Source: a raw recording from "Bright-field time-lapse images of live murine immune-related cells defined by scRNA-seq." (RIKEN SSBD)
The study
The depositors filmed single live mouse cells, then isolated each with an automated cell picker and profiled it by single-cell RNA sequencing, which gave its type. One set covers three cell lines (T cell, leukemia, hematopoietic progenitor), another primary blood cells (CD4+ T, CD8+ T and B cells).

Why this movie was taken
It is one of many recordings linking a cell's label-free appearance to its sequenced type; it was not chosen for a particular event. This cell was assigned to the leukemia line; the three lines were apparently imaged as a mixture (inferred from the file name). Greyscale bright field, one focal plane, Nikon Ti2-E, 20x objective. There is no reporter: brightness is optical contrast and depends on focus. 30 frames, 1 min apart, 0 to 29 min. The field is 32 x 32 µm, enlarged 4x to 0.08 µm per pixel, with fixed contrast and no frames dropped or averaged. The crop appears re-centred on the cell in each frame, so travel across the dish cannot be read. No treatment, stimulus or control is recorded; medium, temperature and substrate are unknown.

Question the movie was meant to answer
What do the outline, surface and internal texture of this cell look like over 29 min, and do they change?

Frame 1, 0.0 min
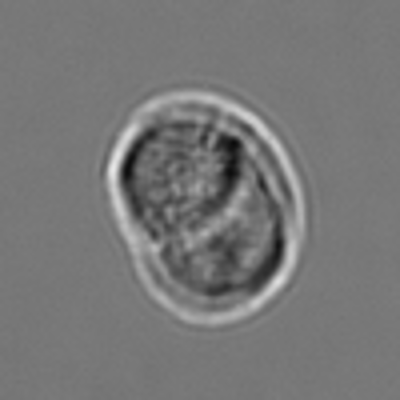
This is a single living mouse leukemia cell, a transformed blood cell that normally grows in suspension with little or no adhesion. A thin actomyosin cortex under the plasma membrane holds such cells round. In other leukocytes, local changes in cortical tension or membrane attachment produce blebs, ruffles or a polarised front and rear. Inside, a large nucleus shares the space with mitochondria, vesicles and other organelles, and their refractive differences make the contrast here. With no stimulus recorded, the recording probes how steady shape and internal organisation are in a cell whose identity was later assigned by sequencing.

The cell now appears intact, with no long protrusions, but its surface is not uniformly tight: a pale, granule-free margin with a double edge runs along part of both flanks, possibly a low bleb, a membrane fold or a sloping edge. It is oval, about 19 by 14 µm, rather than spherical, so its cortex is not evenly rounding it. Its contents form two domains: a rounded, finely granular one and a smoother one with a few darker patches, separated by a curved boundary. The granular part is probably organelle-rich cytoplasm and the smoother part may be the nucleus, with the patches as nucleoli or condensed chromatin, but the reverse is possible. A shallow dent where the boundary meets one flank also leaves open two apposed cells or late division; one frame cannot decide.

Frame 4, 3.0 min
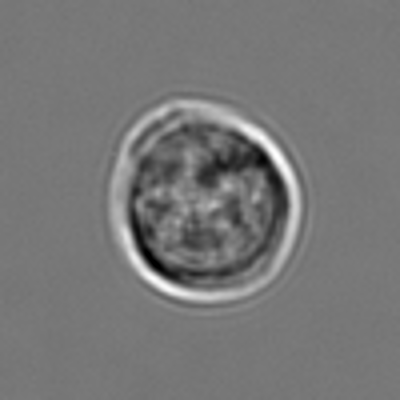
The cell is actively reshaping itself, and within three minutes it goes from elongated to nearly round. It first pinches in on both flanks, so at 1 min a waist separates the broad granular end from a narrower lobe. The waist is gone a minute later, and by 3 min the cell is about 16 by 15 µm. Actomyosin probably contracted around the middle and then relaxed, letting cortical tension round the cell again, as in amoeboid leukocytes.

This reversal weakens my earlier suggestion of late division, since a cleavage furrow normally deepens, and it makes two separate cells less likely, though one lying over the other is not excluded. The internal layout outlasts the waist: at 2 min the granular part and the smoother part with its dark patch still lie much as before, so the waist probably relaxed without a large roll. Only at 3 min have the domains given way to a mottled interior, either because the nucleus and organelles shifted or because the cell then rolled. Clear margins come and go at the surface meanwhile: one covers a shoulder of the cell at 2 min, and at 3 min a shallow clear cap lies along one edge with a thinner margin opposite, possibly organelle-poor cytoplasm in low blebs or membrane folds.

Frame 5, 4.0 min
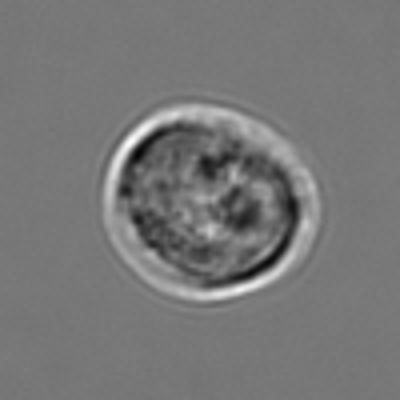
The cell is still remodelling its edge, and it has stretched slightly again, to about 17 by 15-16 µm. The clear cap has gone within a minute, and the granular interior now reaches almost to the membrane there. Paler, granule-poor margins instead lie along the two flanks on either side of that site, the broader one hazy and uneven. That speed fits a shallow bleb or fold being drawn back as cortical actomyosin re-forms, while membrane and fluid cytoplasm spread elsewhere. In other cells a bleb swells for about 10-30 s and is retracted over 1-2 min (PMC4632591). The hazy flank could be ruffled membrane, or simply an edge sloping out of focus.

A dark patch near the middle may be the one seen a minute ago, and a second lies beside it, but the rest of the interior does not match well enough to be sure. The clear margins could therefore have moved partly because the cell turned or tilted. The patches may be nucleoli, condensed chromatin or clustered organelles. No waist has returned, so division gains no support.

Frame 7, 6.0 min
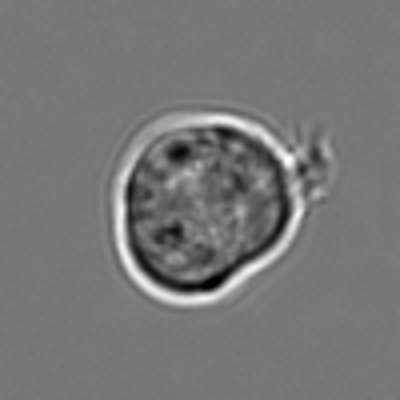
The cell has broken its symmetry, gathering surface membrane into one spiky tuft while most of its edge tightens. By 5 min the pale margins are gone, the body is nearly round at about 15-16 µm, and a small irregular tuft has appeared on the formerly hazy flank. A minute later it projects about 3-4 µm. This suggests that the haze was at least partly loose, folded membrane, perhaps swept together by cortical flow. In other leukocytes, such a tuft can be a ruffling front or a contractile rear (uropod) with retraction fibres. Since re-centring hides travel, I cannot tell which; attached debris is also possible.

A shallow dent has formed on a flank beside the tuft, probably from local contraction, but without a matching furrow opposite, so it does not look like division. The darkest patches now lie in the half away from the tuft, but the interior as a whole keeps its pattern from 5 to 6 min with only a slight turn. The tuft therefore probably grew in place rather than being rolled into view.

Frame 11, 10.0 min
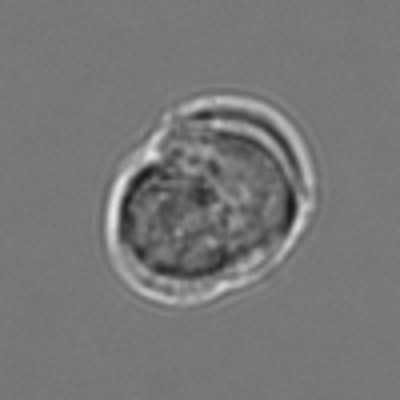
The cell is blebbing repeatedly, most strongly on one side. The tuft disappears by 7 min, when a clear, organelle-free cap lies over that side. A ragged tuft is back at 8 min, the edge is smooth and oval at 9 min, and by 10 min a larger cap about 2 µm deep has risen in the same region, with a notch at one end. In other cells, such caps form when membrane lifts off the cortex and pressure drives fluid cytoplasm beneath it. The sharp inner arc fits the old cortex still holding back the granular contents, though a tilted membrane fold could look similar.

The recurrence makes debris unlikely and suggests, correcting my emphasis on a ruffling front or uropod, that the tuft is crumpled bleb membrane being pulled in. In other cells a bleb expands within about 10-30 s and retracts over 1-2 min (PMC4632591), so one-minute sampling may miss cycles. The larger caps favour one side, as a locally weak cortex would, but thinner double-edged margins line the opposite flank at 7 and 10 min, so loose membrane is not confined to one patch; re-centring hides any migration. The shallow dent persists without deepening into a furrow, and the dark patches can no longer be followed reliably.

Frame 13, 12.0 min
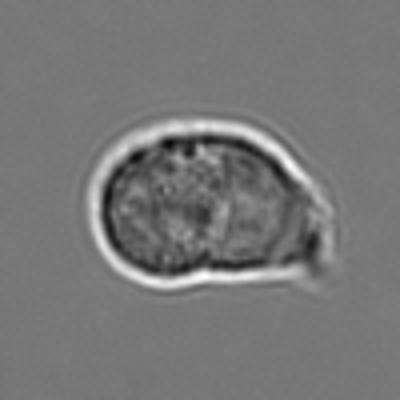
The cell is polarising again: it retracts its large cap and stretches along one axis, with a rounded, smooth-edged pole opposite a tapered, ragged one. By 11 min the cap has flattened into a nearly continuous edge, and a small double-edged fold with a spike sits on the flank next to its former site. A minute later the body has drawn out toward that fold, reaching about 19 by 14 µm, as at the start. The taper suggests cortical contraction gathering slack membrane at one pole, as in a uropod, so I ruled that out too readily; a protruding ruffled front would look similar, and travel is hidden.

The contents have sorted into two parts again, as at the start. A pale boundary with a dark patch beside it crosses the middle, separating a granular, rounded end from a smoother half that faces the taper. The smoother half may be the nucleus or organelle-poor cytoplasm, and the paler strip right behind the tuft is probably fluid cytoplasm pushed into the tapering end. The one-sided dent, hardly visible at 11 min, is back at mid-length where the boundary meets the flank, which fits transient contraction better than a furrow. The dark patch stays near the centre throughout, arguing against a large roll during these two minutes.

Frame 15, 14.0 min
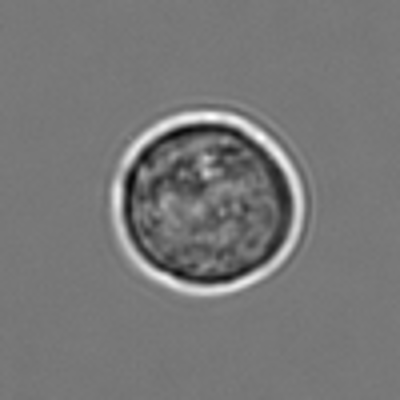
The cell gives up its polarity and rounds up again, much as it did over the first three minutes. By 13 min the ragged, tapered pole has broadened into a blunt end, and the cell has shortened to about 18 by 15 µm. Pale, double-edged margins run along both flanks and around that end, while the opposite pole keeps its crisp edge. A minute later the margins, tuft and dent are gone, leaving a smooth, nearly circular outline about 15 µm across.

The contracted pole probably relaxed, letting its gathered membrane unfold into folds or shallow blebs, before cortical actomyosin drew the surface evenly tight. Tipping end-on could also shorten the outline, but a cluster of bright granules stays near the same flank from 13 to 14 min, arguing against a large roll. Losing the dent altogether further weakens division. The smoother half is still recognisable at 13 min. By 14 min its boundary has gone, but the contents are not evenly mixed: coarse granules stay gathered toward one side and finer texture fills the rest, so some internal asymmetry outlasts the round shape. Nucleus and cytoplasm cannot be told apart.

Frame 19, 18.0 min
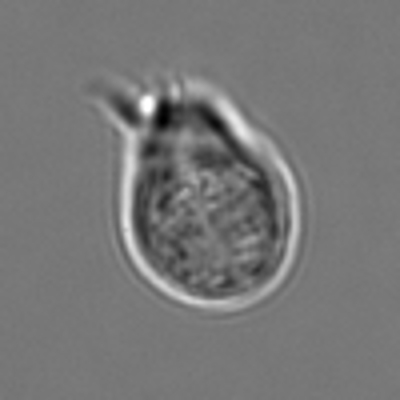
The cell repolarises more strongly than before, passing from a tight sphere to a pear shape with a ragged, tapered pole. It stays round at 15 min, and at 16 min wide, hazy margins surround much of it, with a ragged patch on one flank. A minute later the body is compact again, with one double-edged fold on that flank. By 18 min the body is about 18 by 14 µm, and a tuft about 5 µm long projects from a different, previously smooth side.

Actomyosin probably squeezed the tapering end and bunched slack membrane there, as in a uropod, although a ruffled front would look similar. The smoother, granule-poor neck fits fluid cytoplasm filling the taper while organelles stay in the rounded body. The coarse granules keep facing nearly the same way from 14 to 18 min, while the ragged site jumps more than a third of the way around the edge. That argues against a turn in the plane carrying the old fold round, and weakens my idea of one fixed weak patch of cortex. A tail hidden above or below the body could still have tipped into view, especially as the tuft is partly out of focus.

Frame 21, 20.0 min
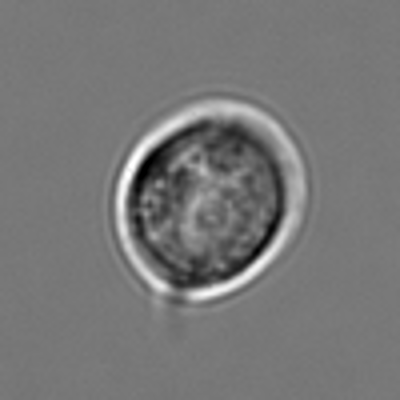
The cell dismantles its tapered pole within a minute and rounds up, so this stronger polarity proves as short-lived as the earlier ones. By 19 min the tuft has gone and the neck has widened into a blunt, granule-poor end, leaving the cell about 18 by 15 µm. The pole probably relaxed, letting its bunched membrane unfold and fluid cytoplasm spread sideways, while the granules stayed mostly in the main body. A minute later the cell is about 16 by 15 µm, with granules filling the former pole and a pale, crescent-shaped margin, perhaps a low bleb or fold, along one flank.

A faint, out-of-focus tuft now emerges about a third of the way around the edge from the lost one. The cell may be starting a new contractile site there, which would fit polarity that switches direction without a lasting axis. A roll could instead have carried the old tuft round, and the reorganised granules cannot exclude it. A small ringed spot near the centre may be a nucleolus or vesicle, or something out of focus.

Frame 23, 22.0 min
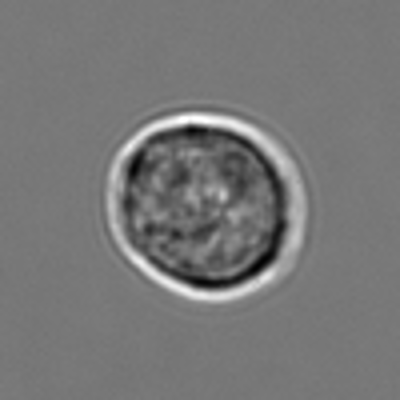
The cell pushes out one broad lobe and takes it back within about two minutes, returning to a smooth, nearly round body of about 16 by 15 µm. At 21 min the faint tuft site carries a blocky, granule-free projection, about 4 µm long and 5-6 µm wide, that is gone a minute later. A distinct boundary at its base holds back the granules, so this may be a bleb inflated across remaining cortex, though its angular outline also fits a thick ruffle or bunched, contracted membrane.

A dark spot by the edge and a dark area near the opposite flank roughly keep their places from 21 to 22 min. That argues against a large roll and favours real retraction, although the lobe may have folded out of focus. Growth at the tuft site favours local activity over an old tuft being carried round. Meanwhile the pale margin on the other flank persists, so the surface does not tighten everywhere at once. The ringed spot is no longer distinct and cannot serve as a landmark.

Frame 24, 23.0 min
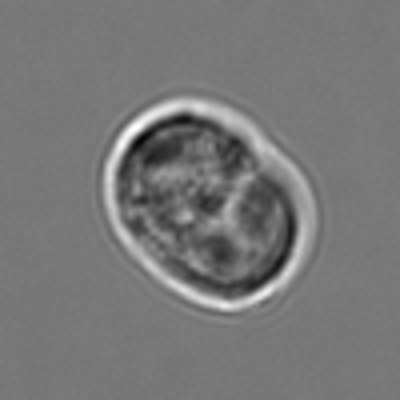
The cell elongates again within a minute, to about 18 by 14 µm, and its contents sort into two domains much like those at the start and at 11-13 min. A shallow dent has formed on one flank, and a pale curved boundary runs inward from it, separating a coarsely granular part from a smoother one with two broad dark patches. The smoother part is probably the nucleus, or one lobe of it, with nucleoli or condensed chromatin as the patches. Contraction near the dent may have pushed it toward one end. A tilt that brings the nucleus beside the organelles rather than above or below them is at least as likely, because the interior pattern of a minute ago can no longer be recognised.

The return of this layout suggests a lasting internal organisation that rounding only obscures. The opposite flank stays smooth, so a division furrow remains unlikely, but two overlapping cells sliding apart is still possible. The pale margin now follows the smoother end from the dent, without a tuft, so this elongation lacks the ragged pole seen at 12 and 18 min.

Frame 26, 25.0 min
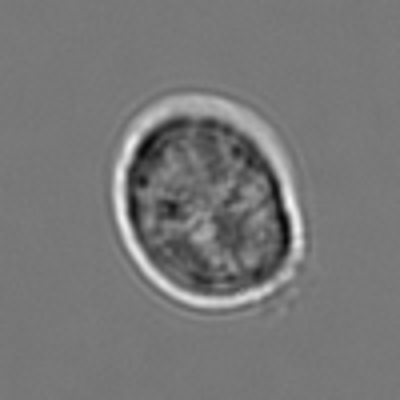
The cell keeps its two-part interior for another minute, then loses it as membrane activity resumes at both ends. At 24 min it is about 18 by 14 µm, and the pale boundary still separates the granular part from the smoother one with its two dark patches. These turn together with the long axis, as parts of one connected structure would. The dent has nearly flattened, again unlike a furrow.

By 25 min the cell is about 17 by 15 µm and evenly mottled, with small dark spots. Because it is still oval, rounding alone does not hide the two domains, as I suggested. Some of the interior pattern carries over from 24 min with little rotation, so a large roll is unlikely; the nucleus may have shifted, or a slight tilt or change of focus may have blurred it.

A shallow, granule-free cap now covers the formerly granular end and adjoining flank, probably a bleb or fold. A small, faint tuft appears near the other end, close to where the pale margin had shrunk, which fits slack membrane bunching there. Contraction at the tuft could drive fluid toward the cap, but the frames cannot show that link.

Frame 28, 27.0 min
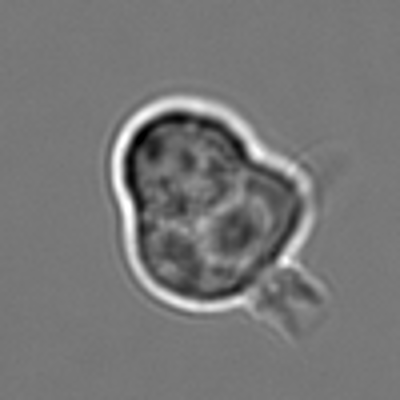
The cell contracts around its middle and gathers membrane at one end, repolarising after its brief pause. At 26 min a dent forms on one flank as the clear cap shrinks, and an out-of-focus tuft pinches out opposite. By 27 min the cap is gone and shallow dents on both flanks make a waist, much like that at 1 min. The flank where membrane pinched out is now an angular shoulder, and a pleated, granule-free tuft about 5 µm long projects near the faint one seen at 25 min; it is probably bunched membrane, though a ruffled front remains possible.

The two domains are already back at 26 min, and by 27 min they are split roughly at the waist into a granular lobe and a smoother, angular one. Both broad dark patches, probably nucleoli or condensed chromatin, lie in the smoother part in both frames. The interior keeps its orientation from 25 to 27 min, so the domains reappeared and the waist formed without a large roll. This supports a lasting layout that a slight tilt or focus change had obscured at 25 min. A furrow separating daughter nuclei should leave one in each lobe, so I still favour reversible actomyosin contraction, although two overlapping cells remain possible.

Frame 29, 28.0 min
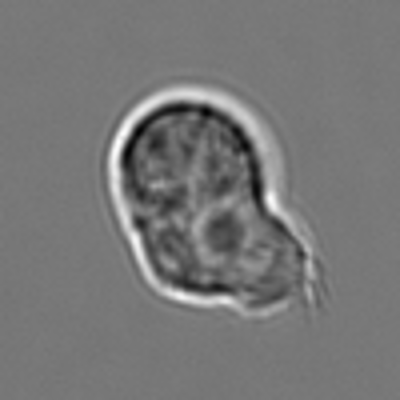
The cell polarises more strongly, turning its waisted shape into a smooth, rounded pole opposite a tapered, ragged one, about 19 by 13 µm. The pleated tuft no longer stands apart. A broad, granule-poor lobe now occupies its place and merges with the body, with only a few fine streaks at its tip. Contraction probably squeezed fluid cytoplasm into this end and smoothed out some of the pleats. The streaks could be retraction fibres or membrane folds.

The sharper dent now lies about 4 µm nearer the tapered pole, and the angular shoulder below it is gone, while the opposite dent has nearly flattened. In crawling lymphocytes, constrictions can shift rearward as the cell passes through them. This fits such motion, but re-centring hides travel, and a new dent could have formed.

The larger dark patch stays in place, arguing against a large roll, but the other patch and the two-part boundary have blurred. The fading waist again counts against a division furrow. A hazy margin along the rounded pole's flank is probably a low fold or bleb.

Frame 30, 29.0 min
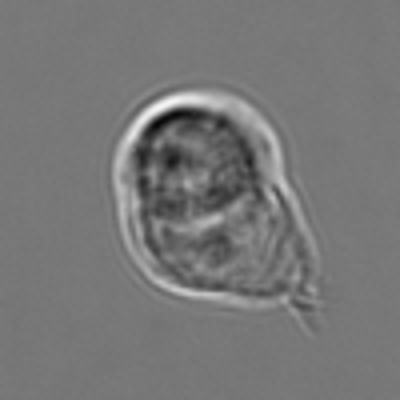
The cell stays polarised and gathers its tapered end to a point, while membrane loosens along both flanks. The broad lobe now narrows to a forked tail about 4 µm long, with the body still about 19 by 14 µm. Contraction probably bunched the membrane here, and the prongs may be retraction fibres as on a uropod, although travel remains hidden. A granule-free cap about 2 µm deep has replaced the hazy margin near the rounded pole, and double edges line the opposite flank, suggesting low blebs or folds.

The dent is now only a shallow angle where the cap meets the taper. It has not moved further rearward, which weakens my suggestion of a constriction the cell was passing through.

The pale curved boundary is sharp again, separating granular contents from a smoother part with a fainter dark patch. This supports a lasting layout, though two overlapping cells remain possible. Over 29 min the cell alternated between round and polarised shapes without visibly dividing.

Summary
This leukemia cell, from a lineage that usually grows in suspension, kept remodelling its shape without settling on one polarity. Actomyosin beneath the membrane probably drives this: even tension rounds the cell, while local contraction tapers it, bunches slack membrane and raises pressure that can lift blebs.

The cell began oval (19 by 14 µm), pinched at 1 min and rounded by 3 min. A spiky tuft formed by 6 min, and clear caps, probably blebs, rose at 7 and 10 min. It elongated with a ragged pole at 12 min, rounded by 14 min, became pear-shaped at 18 min and rounded again by 20 min. A broad lobe came and went at 21-22 min. The cell elongated without a tuft at 23-24 min, then formed a waist at 27 min and a forked tail by 29 min. Its contents shifted between two domains and a mottle. No waist became a division furrow.

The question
The movie answers clearly for the outline and partly for surface and texture. The outline changes within minutes between nearly round (3, 14 and 22 min) and elongated or tapered (0, 12, 18 and 29 min). The surface alternates between smooth (14 min) and bearing clear caps or margins (0, 10 and 25 min) or ragged tufts (6, 18 and 29 min). Internal texture varies from two domains (0-2, 11-13, 23-24 and 26-29 min) to mottled (3-5, 22 and 25 min), with coarse granules gathered on one side at 14-15 min. The interior keeps its orientation across some shape changes (0-2, 5-6, 21-22 and 23-29 min), so these are real reshaping rather than large rolls; elsewhere one focal plane cannot separate the two. It also cannot identify organelles or distinguish blebs from folds, and re-centring hides travel. One cell cannot show what typifies the leukemia line: of two others from it in this dataset, one tapers and tufts throughout and one stays round with only brief small tufts.

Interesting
1. The tapered pole forms, dissolves and re-forms elsewhere (12, 18 and 27-29 min). This could be spontaneous polarity without a lasting axis; some chronic lymphocytic leukemia cells polarise spontaneously in culture (PMC7010256), and T cells without microtubules form only transient uropods (PMC2808253). I am confident of the shape changes. The change of site at 17-18 min is not an in-plane turn, since the granules barely rotate, but tilt is possible. Uncropped 3D imaging with a myosin reporter, with and without a Rho-kinase inhibitor, would test it.

2. Clear caps and ragged tufts recur, and between 6 and 10 min they alternate on one side, with thinner margins opposite. One membrane reserve may be inflated, then crumpled. My confidence is moderate. Membrane and F-actin labels at one-second intervals would show whether cortex re-forms under caps before tufts appear.

3. A curved boundary between granular and smoother parts returns at 0-2, 11-13, 23-24 and 26-29 min, often with a dent where it meets the flank. It may mark a displaced nucleus. Two overlapping cells, which would matter for single-cell sequencing, are possible but less likely: the cell rounds to one smooth 15 µm outline, and another cell of this line is as large while staying round. My confidence in the nucleus is low to moderate. A live DNA dye with z-stacks, plus a doublet check of this cell's transcriptome, could decide.

